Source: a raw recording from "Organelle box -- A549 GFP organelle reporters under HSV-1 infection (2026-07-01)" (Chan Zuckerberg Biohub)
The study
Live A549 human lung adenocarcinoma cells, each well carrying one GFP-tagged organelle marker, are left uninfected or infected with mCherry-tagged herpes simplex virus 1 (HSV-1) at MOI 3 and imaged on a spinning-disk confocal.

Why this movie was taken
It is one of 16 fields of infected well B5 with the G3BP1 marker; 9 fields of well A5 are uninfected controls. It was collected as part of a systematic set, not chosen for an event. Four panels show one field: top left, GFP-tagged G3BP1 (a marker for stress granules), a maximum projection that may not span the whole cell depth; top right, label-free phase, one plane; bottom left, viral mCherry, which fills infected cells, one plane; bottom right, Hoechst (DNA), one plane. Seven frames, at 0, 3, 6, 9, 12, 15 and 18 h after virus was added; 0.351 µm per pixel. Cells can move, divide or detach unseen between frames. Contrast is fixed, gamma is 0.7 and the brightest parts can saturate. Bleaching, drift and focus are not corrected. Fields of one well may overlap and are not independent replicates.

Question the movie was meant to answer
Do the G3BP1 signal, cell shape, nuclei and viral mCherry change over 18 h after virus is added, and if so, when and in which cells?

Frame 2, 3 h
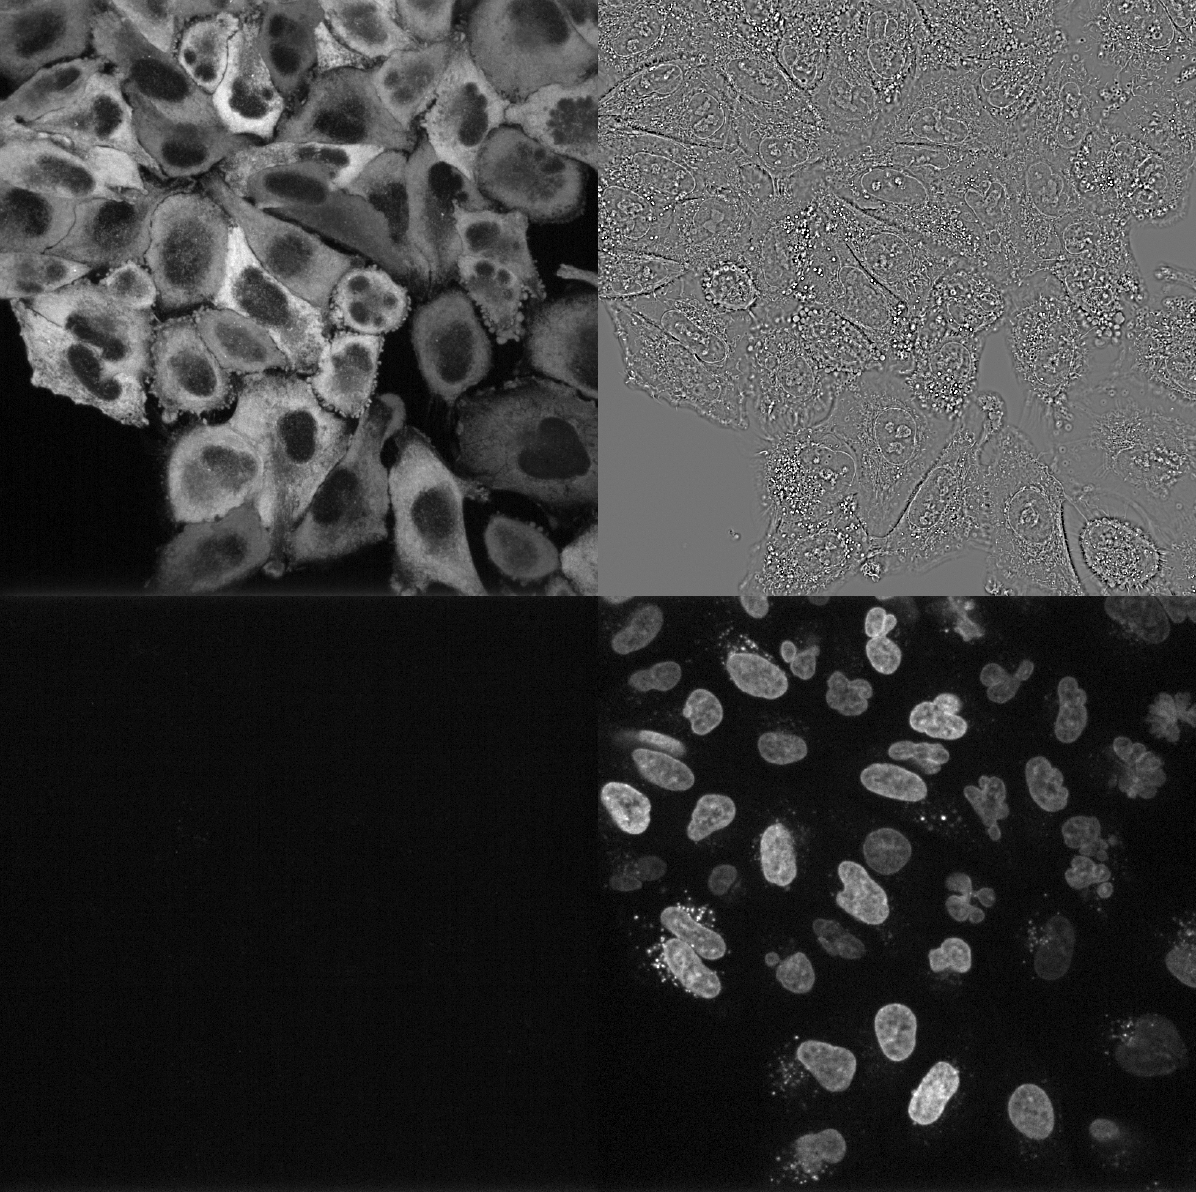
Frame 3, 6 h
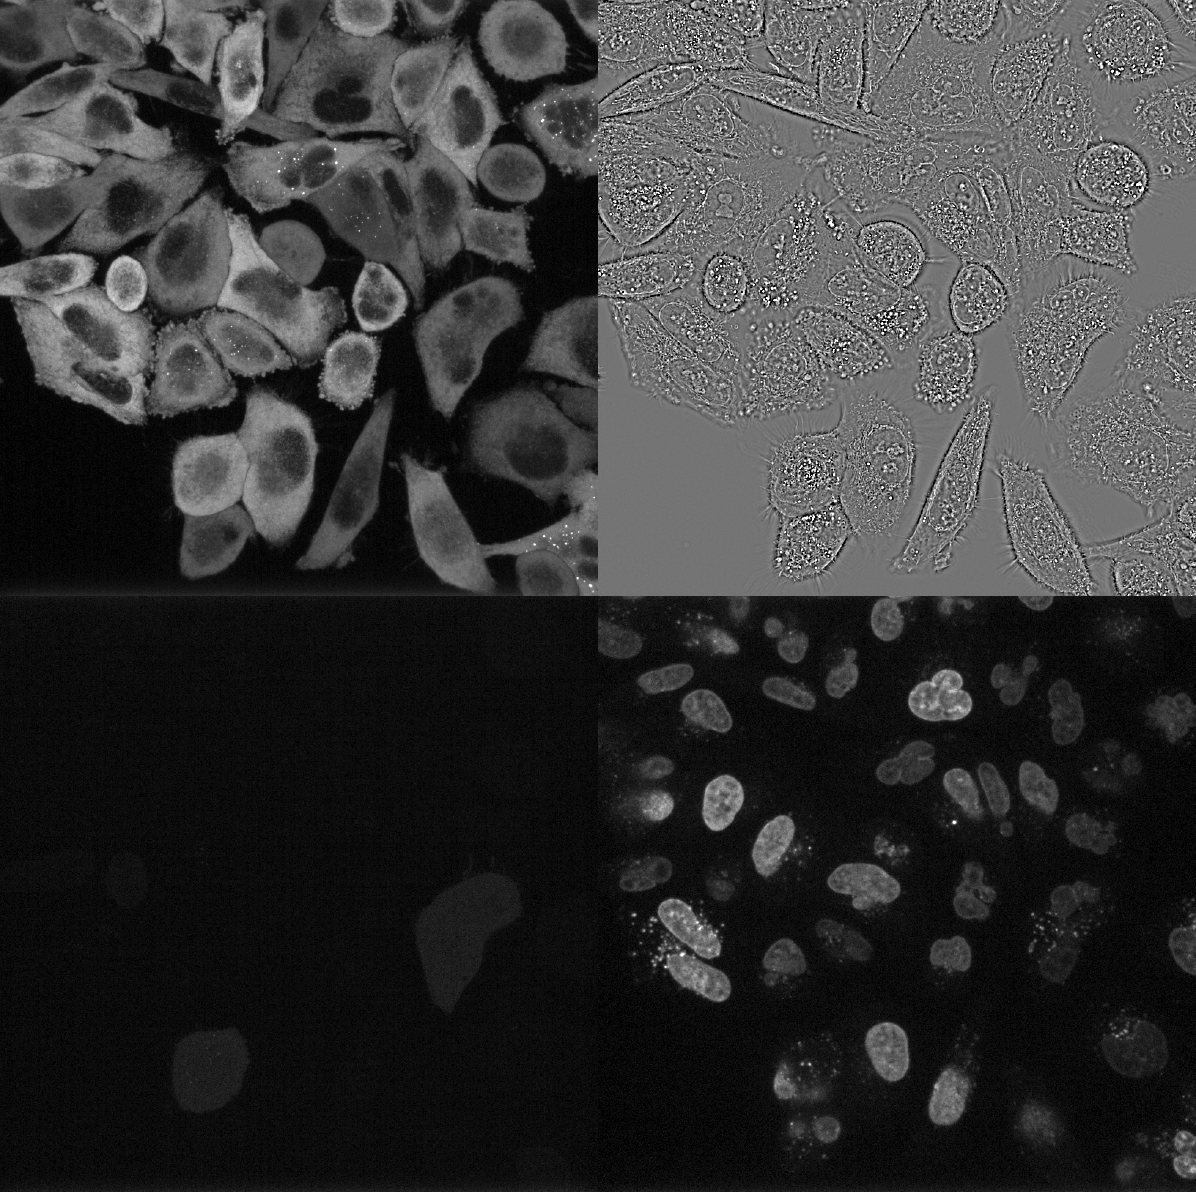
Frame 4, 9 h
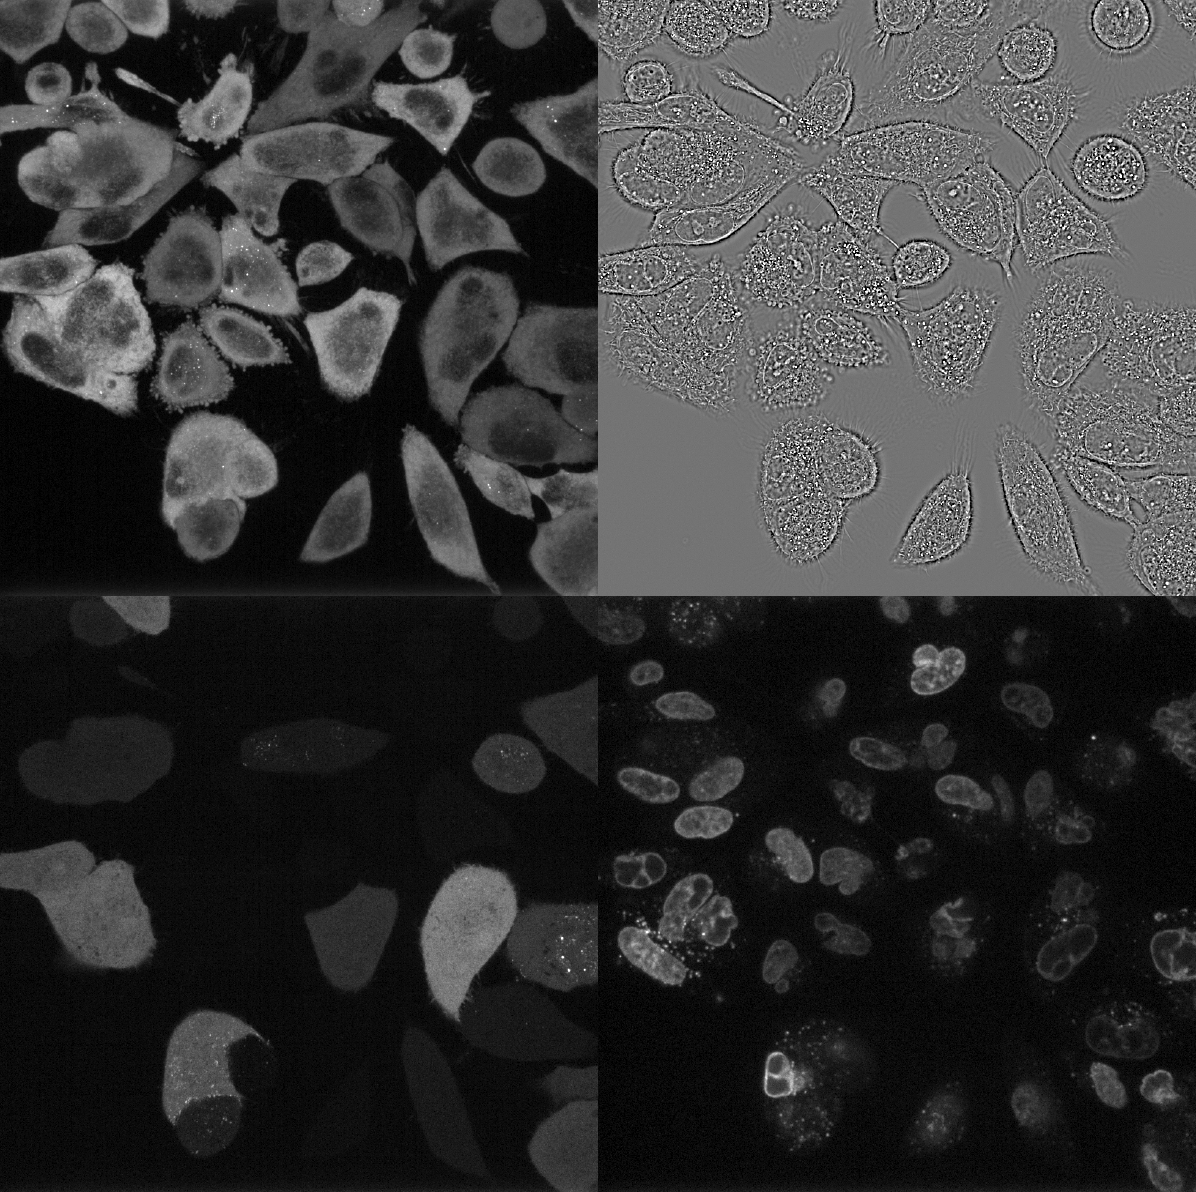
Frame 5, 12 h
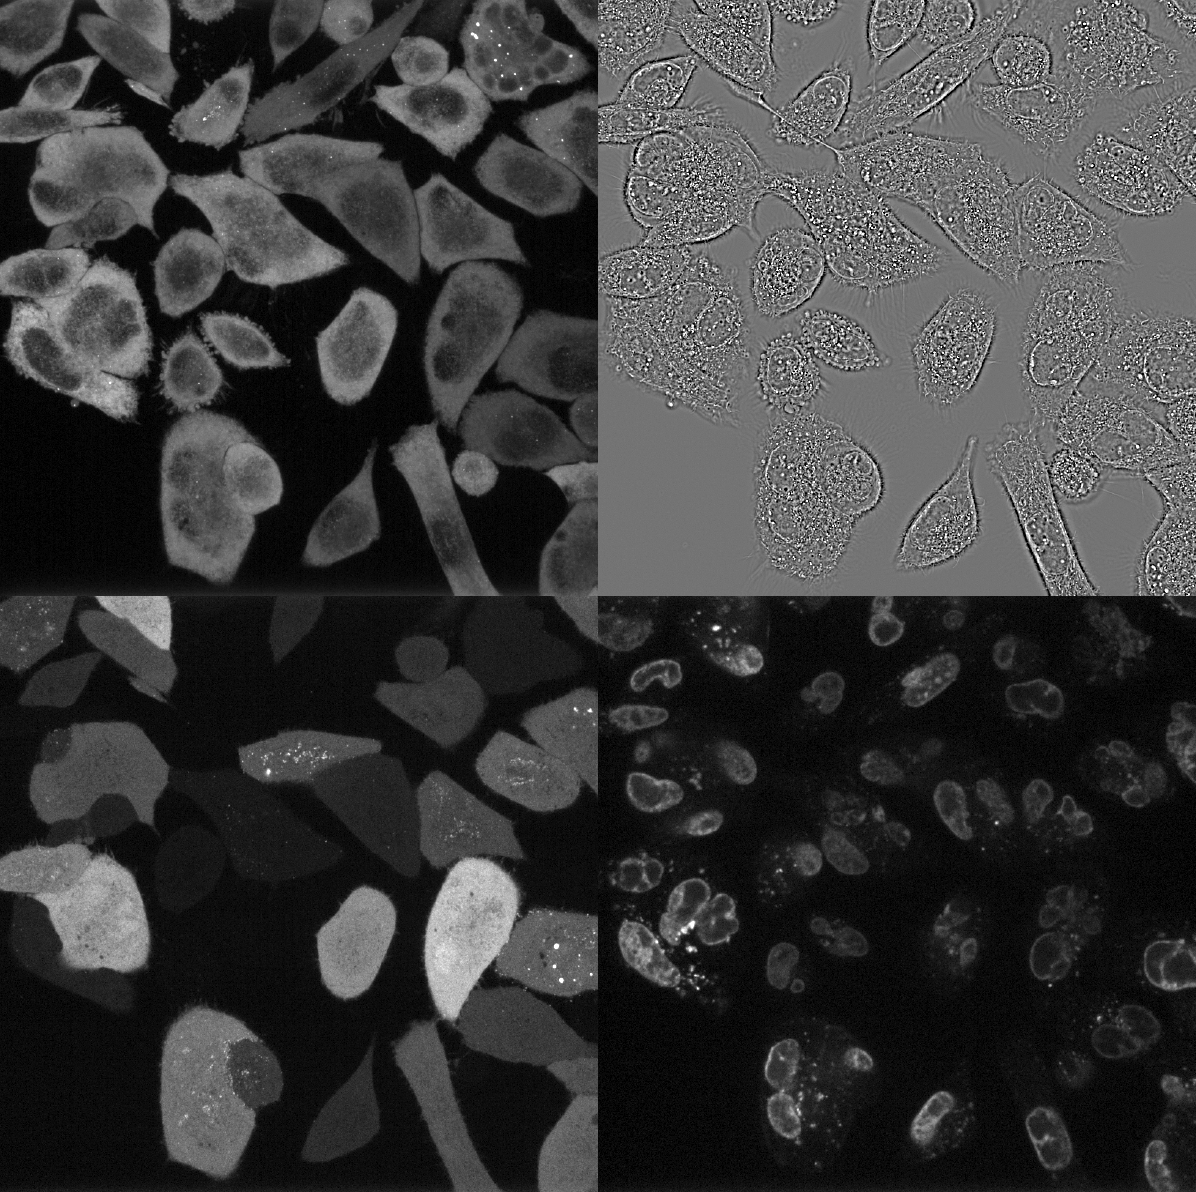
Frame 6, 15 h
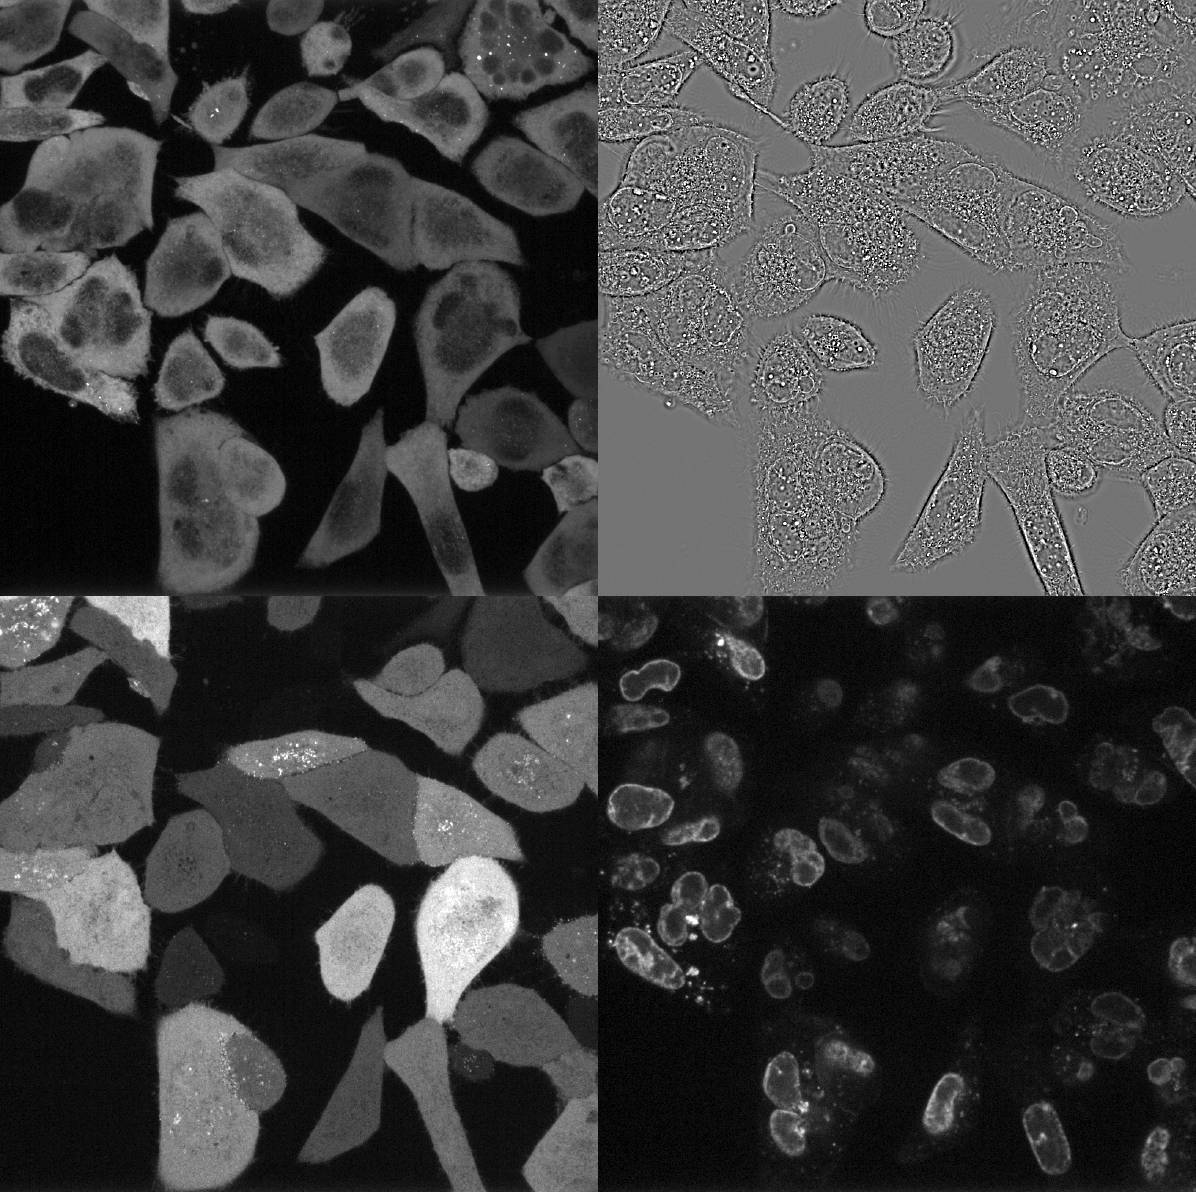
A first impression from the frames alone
G3BP1 foci form and fade while viral mCherry is still near background, and the same cells express later. Seen: the lower-left pair each carry about 13 foci at 6 h, have three and none by 12 h with mCherry near background, and turn positive only by 15 h. The central group follows a similar order, with sparse foci as faint mCherry appears. Known: ICP34.5, Us11 and vhs oppose PKR-eIF2a signalling. Inference: antagonists act below reporter detection, the stress resolves on its own, or the foci mark a delay before productive expression. The order is unusual because granules would be expected to fade with or after visible viral expression.

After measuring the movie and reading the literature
Brief G3BP1 dots appear before visible herpes expression
In 15 hand-picked cells of one herpes-infected well, small dots of the stress-granule protein G3BP1 appeared while the viral red marker was still invisible, thinned out by more than half in 14, and 14 later turned red; what causes the dots and what ends them was not tested.

What is missing comes first: no UV-inactivated or mock inoculum, no mutant, no second granule marker and no exhaustive tracking, and one well per condition. Cause and mechanism are therefore untested.

HSV-1 carries several proteins that prevent translation arrest, and a review states that wild-type strains do not accumulate stress granules. The first reader saw G3BP1 foci come and go before viral mCherry.

The order is there. In the lower-left pair, the right cell has 9 foci at 6 h and 2 at 9 h with mCherry at background, and is faint red at 15 h. The left cell peaks at 9 h (9 foci) and has 2 at 12 h, when mCherry (3.9) is doubtful, then 27.9 at 15 h. In the central group 1 of 3 cells loses foci before detectable mCherry; in 2 of 3 loss and onset share an interval.

Over 15 hand-picked cells in four fields of one well, foci peak in the dark state in 15, fall by more than half in 14, and 14 later turn red. The fall is clearly before detectable mCherry in 7, ambiguous in 5, with onset in 2, absent in 1. Two uninfected fields have no strict clusters at any time.

Measurements against the reading: one infected field has 13 clustered foci at 0 h; a looser detector finds 13 small clusters in controls; one field has dense foci in already red cells at 6 h; foci are again numerous in red cells at 15-18 h; two tracked cells keep several foci while expressing; and 80-100% of cell area is red by 18 h, so later expression is expected of nearly any cell.

Could the data processing produce it? The maximum projection may not span the cell, so foci could leave the range and seem to fade; mCherry is one plane with 8-bit, gamma-compressed values, so onset could be missed; and 3 h spacing cannot order events inside an interval or exclude several pulses. Projection does not easily explain the bursts themselves, since retracted neighbours and the controls lack them. The Hoechst and mCherry coincidence test was negative but had no positive control.

The best reading is a transient condensate response early in infection or just ahead of it. Reporter lag alone could make the order ordinary: vhs arrives in the virion. The foci may be RNase L-dependent bodies, which A549 cells make.

Nearest opened paper: PMC4810271. What remains new is a live single-cell burst ahead of reporter onset in some cells of one well; I found no such report in a limited open-access search, and key vhs papers were not opened. Next: 10-minute imaging with PABP or eIF4G and ICP4, in RNase L and PKR knockouts, with UV-inactivated virus.

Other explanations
1. RNase L-dependent bodies rather than canonical stress granules (about 35%, identity of the foci). For: small, round, punctate, A549 cells (PMC7008361). Against: vhs limits dsRNA (PMC6821131, abstract). Not separable with G3BP1 alone.
2. Stress not due to that cell's own infection: inoculum, interferon, dying neighbours, or a difference between the two wells (about 20%). For: B3 c keeps foci and never turns red; some clusters exist at 0 h; one well per condition. Against: clusters fall to 0 at 3 h in all four infected fields before the 6-9 h wave.
3. Reporter lag (about 70% likely to contribute): infection is under way but mCherry, one plane, is too dim. For: retraction and Hoechst dimming precede mCherry. It would make the order ordinary. Against: nothing here excludes it.
4. Projection or rounding effect on the counts (about 10%). For: cells retract between 3 and 6 h and foci outside the projected range would be missed. Against: many retracted neighbours have no foci, and foci vanish in cells of little changed shape (main R).
5. Autofluorescent or dye-loaded vesicles (about 5%). Against: clusters absent in controls; no Hoechst or mCherry excess at the foci (|z|<=1.5, 14 field-times). That test is weak: it had no positive control and compares a projection with single planes. For: Hoechst specks lie near the foci of main R at 6 h.

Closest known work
Nearest opened: PMC4810271, a review of alphaherpesviruses and translational arrest. It says stress granules do not accumulate with wild-type HSV-1 F and KOS, that spontaneous granules form late with vhs-defective HSV-1, and that vhs acts from the start, ICP34.5 after DNA synthesis, gB and Us11 late. Same: granules opposed early, below what a reporter would show. Left as new: a transient burst in single cells, seen live, ahead of reporter onset, in a minority of cells of one well; not its cause.
PMC7008361 (opened in passages): RNase L-dependent G3BP1 bodies in A549 and U-2 OS after poly(I:C). Same line and form; no herpesvirus course.
PMC11083458 (opened in passages): VZV and MDV vhs homologues induce G3BP1 granules when expressed alone; summarises vhs-null HSV-1 granules; no infection order.
Abstracts only: PMC6821131 (vhs limits dsRNA); PMC5671993 and PMC6570482 (HSV-1 onset and antiviral state vary between cells); PMC6548403 and PMC4690851 (early or transient stress granules with Sindbis and poliovirus); PMC11998503 (pseudorabies IE180 suppresses granules through G3BP). Dauber 2016, Burgess and Mohr 2018 and Finnen 2014 were not opened and could contain transient granules with wild-type virus.

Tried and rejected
First two spot detectors were dominated by cytoplasmic grain and noise in dark nuclei and gave more spots in controls; rejected after the overlay. A check returned no output. Whole-field totals are not used to claim an infection effect.
Withdrawn on checking: 'about ten' cells lose foci before mCherry (now 7 clear, 5 ambiguous); 'cells that keep foci stay dark' (rests on B3 c alone; B3 b and B15 A keep foci and express); 'foci first occur at 6 h' (B5_5 has 13 clustered at 0 h).
Rejected: foci exclusive to mCherry-dark cells (B5_3; 15-18 h foci). Not run: positive control for the coincidence test, exhaustive tracking, matched non-bursting cells. B5_3 cell a was left out because it could not be followed at the field edge. Raw z-stacks are not available here.

